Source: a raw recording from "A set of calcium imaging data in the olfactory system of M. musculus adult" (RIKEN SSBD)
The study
In vivo two-photon GCaMP imaging of the adult mouse olfactory system (sensory neurons, their axon terminals in glomeruli, mitral/tufted cells), comparing activity during nasal airflow and during odors at several dilutions.

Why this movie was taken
It is a blank (no-odor) trial, inferred from the file name, in a concentration series with benzaldehyde- and valeraldehyde-containing mixtures, so it can serve as a comparison for the odor trials. The mouse is tracheotomized, with artificial sniffing, one cycle per 0.6 s (inferred). GCaMP3 (brighter when calcium rises) is in mitral/tufted cells of the olfactory bulb, inferred to be dendrites in glomeruli. Both panels show the same 509 x 24 µm strip (0.66 µm per displayed pixel). Top: gray fluorescence, lightly smoothed. Bottom: dF/F against the 48-53 s mean, 4 µm blur; black no change, red +30%, yellow +80%, white +150% or more, blue -25%, cyan -50%. 207 frames, 0.106 s apart, each the mean of 3 scans, cover 48.0-69.8 s of a 73 s recording. No stimulus or breathing trace exists; odor trials in this series start at about 55 s (inferred). No motion or bleaching correction, so drift or focus shifts can appear as dF/F changes.

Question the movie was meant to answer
Without odor, does mitral/tufted fluorescence change over the trial or with the sniff cycle, and if so where and when?

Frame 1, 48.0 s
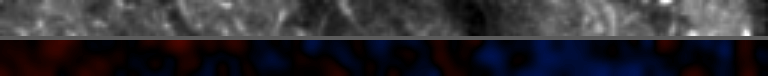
Mitral and tufted cells, the output neurons of the olfactory bulb, probably appear here through their apical dendrites, which branch into tufts inside glomeruli. In each glomerulus, sensory axons carrying the same receptor release glutamate onto these tufts, while periglomerular and short-axon cells restrain them. Calcium enters the dendrites through glutamate receptors and voltage-gated channels, and GCaMP3 brightens. Because the mouse is tracheotomized, air is drawn through the nose independently of its breathing. Other work shows that airflow alone can excite some sensory neurons mechanically, so this blank trial asks whether sniffing without odor drives the output cells. At about six frames per 0.6 s cycle, a rhythm could be resolved, though GCaMP3's slow decay would flatten it.

The cells now appear to be near rest. GCaMP3 outlines mottled neuropil and fine, bright processes, probably tufts and dendritic branches, separated by dim gaps that may be vessels or spaces between glomeruli. Calcium signal is slightly above the 48–53 s mean in patches of the neuropil at one end and slightly below it across a broad stretch toward the other, with no strong focal rise. One frame cannot tell sniff phase from spontaneous activity, noise or small focus differences.

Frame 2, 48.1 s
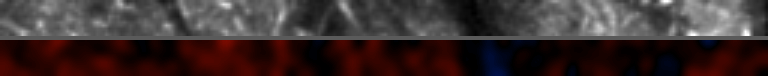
Mitral and tufted dendrites brighten slightly almost everywhere within about 0.1 s. The stretch that sat below the 48–53 s mean has returned to about that level, and most neuropil elsewhere is now about 5-7% above it. Only a patch beside the dim gap, where there is little labelled dendrite, stays clearly below.

The strip is long enough to cross several glomeruli, so a nearly simultaneous rise needs something they share. Airflow could provide it: a sniff that mechanically excites sensory neurons of many receptor types would depolarize many tufts together, and calcium can enter that fast. In other anesthetized mice, about two thirds of tufted cells and a smaller share of mitral cells follow the sniff in their calcium without odor (PMC7378796). Tissue movement through the focal plane could also brighten many dendrites at once, although the fine processes do not shift sideways. A sniff-driven signal should return about every 0.6 s; one step cannot show that.

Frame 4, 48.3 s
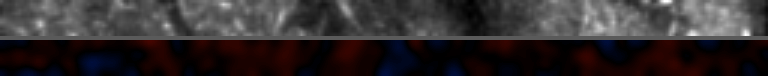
The mitral and tufted dendrites settle back toward their 48-53 s mean, so the widespread brightening does not develop into a sustained response. The end group is already falling at 48.2 s, when the dendrites beyond the dim gap are still rising, to about +3 to +8%. By 48.3 s all groups are within a few percent of the mean.

The fall is gradual and small, some 4 points over two frames in the end group, and calcium can explain it. Dendrites must pump calcium out and GCaMP3 must release it; in beating heart cells GCaMP3 signals decay in about 0.2 s (PMC4630588), fast enough to follow part of a 0.6 s cycle. The later peak beyond the gap suggests that glomeruli take up the drive at slightly different times, as expected if receptor types differ in how they respond to airflow, although one cycle is weak evidence. The scattered spots below the mean change place from frame to frame and are probably photon noise. Movement through focus remains possible, and less than half a cycle has passed.

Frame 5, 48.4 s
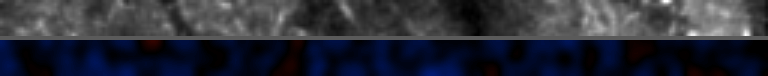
Mitral and tufted dendrites dip about 2-4% below their 48-53 s mean along almost the whole strip. This continues the decline that began after 48.1 s in the end group and after 48.2 s beyond the dim gap, so the fall from peak to low takes about 0.3 s and is shared by all groups.

Falling calcium between two sniffs would lower many tufts together at this pace: once sensory axons stop releasing glutamate, calcium channels close, pumps clear the dendrite and GCaMP3 dims. Inhibition from periglomerular cells recruited by the same sniff could speed the fall, but nothing here isolates it. A shared movement through focus would look similar, though the bright spots and fine processes stay in place.

The brightening at 48.1 s and this dip are about half a sniff cycle apart. A sniff rhythm predicts another rise near 48.7 s, although airflow-linked tissue movement could keep the same time.

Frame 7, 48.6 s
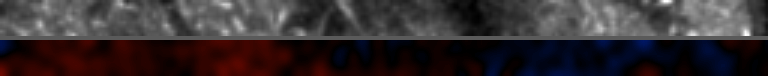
Mitral and tufted dendrites in one half of the strip now rise together above their 48-53 s mean. The dip persisted at 48.5 s, and the rise to about +5 to +7% took one frame. It is strongest in the neuropil between the dark seam and the fine processes, a patch roughly 60 µm wide, which would suit a glomerulus. The group between the fine processes and the gap has only just passed its mean, and the neuropil beyond the gap is still about 2% below.

The timing, about 0.5 s after the 48.1 s brightening, is within one frame of the predicted next sniff. The uneven pattern could mean that only some glomeruli respond to airflow, or that all respond but some later: in the previous cycle, too, the dendrites beyond the gap peaked about one frame after the end group. Different receptor types may be excited at different phases of the airflow. If so, the dendrites beyond the gap should rise next. Movement is a weaker explanation, because the fine processes hold their position.

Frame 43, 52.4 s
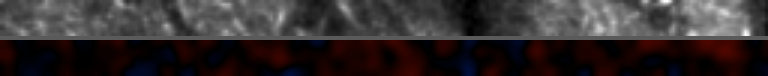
Mitral and tufted dendrites repeat the same small rise and fall about every 0.60 s through this interval, the period of the artificial sniff, with no sustained calcium rise in any group. The interval lies within the baseline window, so an average near zero is partly built in, but the rhythm is not: each group swings about 4-6% either side of its mean, most strongly between the fine processes and the dim gap.

No glomerulus is the only airflow-sensitive one. The dendrites beyond the gap did rise, about 0.1 s after those at the other end, and that lag persists from cycle to cycle. Mechanical excitation of sensory axons whose receptor types prefer slightly different phases would do this; other work finds airflow responses in about half of sensory inputs and a larger share of mitral-cell glomeruli (reviewed in PMC13116878). The dendrites do not move sideways measurably with the rhythm, and a fall from peak to low takes about 0.2-0.3 s, which GCaMP3 can follow. Calcium is therefore the likelier source, although movement in depth is not excluded. An arched process beyond the gap brightens briefly near 50.0 s, to about +14%, and fades again.

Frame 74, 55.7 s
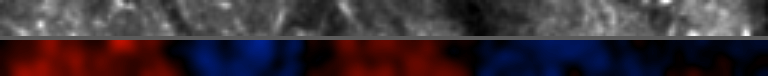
Mitral and tufted dendrites in two glomerulus-sized groups now respond much more strongly than to earlier sniffs. After the usual low at 55.1 s, the group at the end before the dark seam and the group between the fine processes and the dim gap reach about +15% at the 55.4 s sniff, against about +5% in the cycles before. Both fall back by 55.6 s, the second almost to baseline, and are rising again at 55.7 s, a little earlier than the other groups.

The two groups are roughly 120 and 85 µm wide, and their limits follow the seam and gap, as expected if particular receptor inputs drive them. The dendrites between the seam and fine processes stay in their ordinary sniff rhythm; their present low, about -7%, is the usual one between sniffs. Those beyond the gap still rose with the 55.4 s sniff, and their dip also looks ordinary so far. Inhibition between neighbours is therefore not shown yet. The timing matches the onset of responses in the odor trials of this series, so a change in airflow or trace odor when a valve switches is the likeliest trigger; a spontaneous bout starting just then would be a coincidence.

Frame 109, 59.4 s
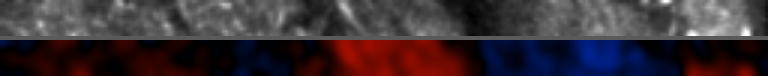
Two groups of mitral and tufted dendrites pass through the peak of a sniff-locked response without odor. The end group reaches about +28% at 55.9 s and the group between the fine processes and the dim gap about +30% at 56.5 s, with parts above +40%. Each rises with every sniff, about 0.6 s apart, and between early sniffs they stay above baseline, so a sustained calcium rise carries an enlarged rhythm. The swing between the processes and gap grows from about 13 to 20 points, more than brighter resting fluorescence alone would give, which points to more calcium entering per sniff.

The two groups then part. The end group adapts, its peaks falling to about +9% by 58.9 s, while the other still reaches +22% and is rising again at 59.4 s. Sensory adaptation or stronger local inhibition could separate them.

The dendrites between the seam and processes keep their ordinary rhythm. Those beyond the gap sink to about 5-7% below baseline and their swings shrink, while the far-end patch gains about 5%. Movement or bleaching should not lower and flatten one group selectively; lateral inhibition, or reduced sensory input to that group, fits better.

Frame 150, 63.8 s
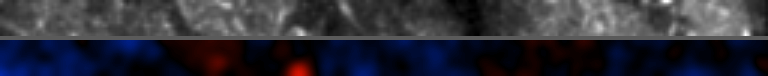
The sniff-locked response ends. The mitral and tufted dendrites between the fine processes and the dim gap still peak at about +20% at 59.5 s and +15% at 60.7 s, give a last small peak of +7% at 61.3 s, and sit about 7% below baseline from 61.6 s. The end group had already lost its rise by about 60 s. Counted from 55.4 s, the response spans eleven sniffs, about 6 s, and it stops when responses in the odor trials begin to fall, which suggests a timed valve event more than a spontaneous bout.

As the drive ends, the dendrites beyond the gap recover: their peaks return above baseline from 62.0 s and their swings regain their earlier size. Release from inhibition, or return of their own airflow input, would explain this; bleaching would not.

A rounded structure about 15 µm across, beside the fine processes, brightens slowly from about +10% at 60 s to +33% at 62.6 s, and remains about 16-23% up at 63.5-63.8 s. It is probably a tufted cell body. The same spot also rises late in odor trials of this series, which favours a delayed, slowly cleared calcium response over drift into view.

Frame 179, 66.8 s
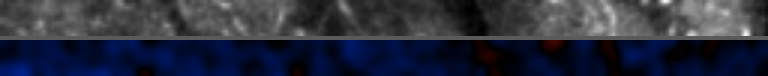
Mitral and tufted dendrites now share a low state with no glomerulus-sized group raised: cycle averages lie about 3-8% below the 48-53 s mean. The two groups that responded to the valve-timed event are the lowest, at about -6 to -7%; the others are nearer -3 to -5%. Slow bleaching could lower all of them by a few percent, and the extra drop in the formerly active groups could be reduced tonic drive or lasting inhibition.

The sniff rhythm continues, lowest at 66.4 s, back near baseline over the next two frames and falling again at 66.8 s. Airflow therefore still modulates every group but raises none. In the two formerly active groups the swing is about a quarter smaller than before the response, more than the loss of brightness explains, as weaker input per sniff would produce; between the seam and processes it is little changed. A movement rhythm would not be expected to single out those two groups.

The rounded structure stays in place while its signal declines from about +15-20% to near baseline by 66.4 s, with little sign of the sniff rhythm. Slow calcium clearance from a cell body fits this better than movement out of focus.

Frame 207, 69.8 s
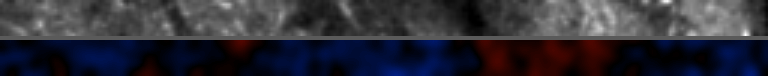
The mitral and tufted dendrites remain slightly below baseline and keep following the sniff to the end of the trial. The last change is a rise just beyond the dim gap: about -11% at 69.5 s, above baseline in patches by 69.7 s, and a band roughly 85 µm wide averaging about +5% at 69.8 s, while the end group has already turned down. The dendrites beyond the gap have lagged the end group by about 0.1 s throughout, so this is probably their later phase of one larger-than-usual sniff response, not a new event. An arched process there also brightens to about +12% near 67.3 s, as it did near 50.0 s; calcium in one dendrite or a small shift in depth could cause it.

The strip-wide low at 69.4-69.5 s comes 3.0 s after the one at 66.4 s, or five sniff cycles, as an airflow rhythm predicts, and the tissue does not shift sideways with it.

Over the whole trial, airflow drives a weak rhythm in every group, and two groups add a 6 s sniff-locked response starting near 55.3 s. Without odor, calcium in the output cells is therefore not silent.

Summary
Mitral and tufted dendrites receive glutamate from sensory axons in glomeruli and are restrained by local inhibitory neurons, so GCaMP3 reports the balance of drive and inhibition. Throughout this blank trial every group rises and falls about 4-6% with the 0.60 s sniff cycle, and dendrites beyond the dim gap peak about 0.1 s after the end group. At 55.3 s two groups begin a stronger response. The end group peaks at +28% (55.9 s) and adapts to baseline by about 60 s. The group between the fine processes and gap peaks near +30% (56.5-57.2 s), with parts above +40%, and declines until 61.4 s. The far-end patch gains about 5%. Dendrites between the seam and processes do not change; those beyond the gap fall 5-7% below baseline with smaller swings and recover from 62 s. A rounded structure, probably a tufted cell body, rises late, peaks at about +33% at 62.6 s and fades by 66.4 s. Afterward the two responding groups rest about 6-7% below baseline.

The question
Yes. Without odor, fluorescence follows the sniff everywhere and also changes over the trial, in particular groups, from 55.3 to 61.4 s. The rhythm is probably mostly calcium. The tissue moves sideways by less than 0.1 µm with it, and in a benzaldehyde 1:100 trial the swing of the group between the processes and gap drops from about ±5.5% to ±0.5% as its mean falls to -15%, while neighbours keep swinging. Movement would not stop in one group. The 55.3-61.4 s response starts and ends with the odor responses of the series. It is unlikely to be a mislabelled odor trial: the group between the seam and processes averages about +60 to +85% early in all four odor trials compared, but does not respond here. The end group rises by a similar +10 to +16% in blank and odor trials, so its early response probably reflects something common to all, such as an airflow or pressure step at the valve, or residual odor. A rise in that group should not be counted as odor-evoked without subtracting this blank. No airflow or valve trace exists to decide the trigger.

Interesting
1. The responding group between the processes and gap enlarges its sniff swing from about 13 to 20 points, roughly 1.5-fold, when its mean brightness rises only about 1.2-fold. More calcium therefore probably enters per sniff (moderate confidence). Test: record airflow, co-image a calcium-independent red marker, and pause sniffing; the rhythm should stop with the airflow even if breathing continues.

2. Dendrites beyond the gap lose mean signal and about a third of their swing only while others respond. In a valeraldehyde 1:8100 trial the same region falls about 10% and loses most of its swing, then recovers. Other work describes odor-evoked suppression in mitral/tufted glomeruli that grows with overall excitation (PMC11908152). Inhibition between glomeruli is likely, but reduced sensory input is possible (moderate confidence). Test: image sensory axon terminals; if they keep their rhythm, the suppression arises in the bulb.

3. The rounded structure brightens at the same place late in this blank and, more strongly, in both 1:8100 trials, peaking near 62.5 s; at 1:100 it peaks earlier. This looks like slow or delayed calcium in one cell, not drift (moderate confidence). Test: image a larger field and vary stimulus length; a response to stimulus offset should move with it.

